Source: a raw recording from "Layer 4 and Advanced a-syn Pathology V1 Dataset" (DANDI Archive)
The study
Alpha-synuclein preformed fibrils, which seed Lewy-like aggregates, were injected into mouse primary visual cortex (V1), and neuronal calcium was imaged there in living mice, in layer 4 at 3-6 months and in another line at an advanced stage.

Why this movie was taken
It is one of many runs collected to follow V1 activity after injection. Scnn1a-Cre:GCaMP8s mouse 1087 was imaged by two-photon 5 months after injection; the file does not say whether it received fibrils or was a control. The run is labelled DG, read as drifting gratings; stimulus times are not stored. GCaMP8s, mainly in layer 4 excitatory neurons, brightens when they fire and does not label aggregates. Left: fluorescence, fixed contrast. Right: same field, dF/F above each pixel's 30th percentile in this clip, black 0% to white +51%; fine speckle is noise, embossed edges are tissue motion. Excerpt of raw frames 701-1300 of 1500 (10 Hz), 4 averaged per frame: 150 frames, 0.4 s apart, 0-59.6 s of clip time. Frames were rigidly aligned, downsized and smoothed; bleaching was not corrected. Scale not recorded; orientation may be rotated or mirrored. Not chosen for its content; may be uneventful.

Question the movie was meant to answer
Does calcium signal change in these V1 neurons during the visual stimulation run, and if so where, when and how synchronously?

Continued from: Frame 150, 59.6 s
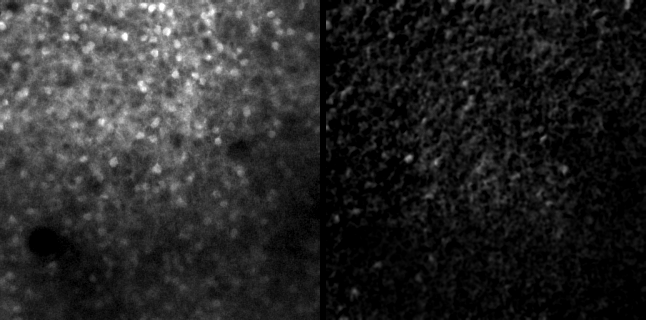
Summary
Layer 4 excitatory neurons in mouse V1 receive thalamic input, excite one another and pass activity to other layers. Spiking lets calcium in, GCaMP8s brightens, and the signal fades as calcium is cleared. Throughout the clip, small, changing sets of separated somata were active while most stayed quiet: of 49 responsive cells followed, about 4 were active per frame on average and at most 13. Two distant cells rose together at 6.8-7.2 s and again at 10.4 s. Ensembles formed around 8.4-10.0 s, 20.0 s, 26.4 s and 32.8-34.0 s, followed by close neighbours at 41.6 s. A margin cell burst at 44.4 s. Two cells on the larger vessel's side fired near 50 s and again at 54 s. Another separated pair near that vessel fired together at 45.2 s and 57.2 s. Fluorescence of the whole field also swung between about 10% below and 22% above baseline, often within 0.4 s. Neuropil and quiet somata swung together, usually without matching displacement, so focal shifts do not explain most of it. Coherent neuropil activity is plausible, but a change in excitation or collected light was not excluded. Real tissue shifts also occurred, most clearly after about 46 s.

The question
The movie answers this partly. Calcium signals do change in individual neurons. Clear examples are the distant pair at 7.2 s, the local group at 20.0 s, the burst at 44.4 s and the cells at 50.0-55.2 s and 57.2 s, because they far exceed or outlast the background. Responders are scattered and mostly asynchronous, with a weak overall tendency to rise together and a few groups starting within 0.4-0.8 s. The number active at once barely exceeded that expected from time-shifted traces. In other mice about 90% of layer 4 neurons respond to gratings [PMC7092962], but different stimuli recruit different cells, so sparse activity here is not evidence of a defect. The field-wide swings are synchronous in fluorescence, but their source is unresolved. Without stimulus times, no response can be tied to a grating, and the clip shows neither a fibril effect nor its absence.

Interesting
First, the separated pair near the larger vessel fired together at both 45.2 s and 57.2 s. Their correlation, 0.88, was the only one to exceed the range expected among all pairs of time-shifted traces. They may share tuning, input or a connection. Confidence is fairly high for co-activation, low for the cause. The full run with stimulus times would test it. The two long-active cells at 50 s and 54 s were more loosely related (0.56), one rising almost a second before the other at the second episode.

Second, close neighbours were active together but diverged. The pair near 26.4 s was correlated but exchanged dominance, while two members of the 38-42 s trio peaked at different times. Local excitation or shared input could start them, with different thresholds or inhibition separating them. Confidence is moderate that they diverged, low about the cause. Neuropil-subtracted traces and single-cell optogenetic stimulation would help.

Third, rapid field-wide swings also appeared in the four other recordings compared, including a spontaneous run, so they are not specific to this clip or to visual stimulation. Neuropil in mouse V1 is known to fluctuate coherently [PMC5519560], but labelled somata and the smaller vessel's lumen changed nearly in proportion here, so a light-level change must be ruled out. Confidence is fairly high that displacement is not the main cause, low about what is. A calcium-insensitive reference fluorophore, laser-power records, and running and pupil recordings would separate these.

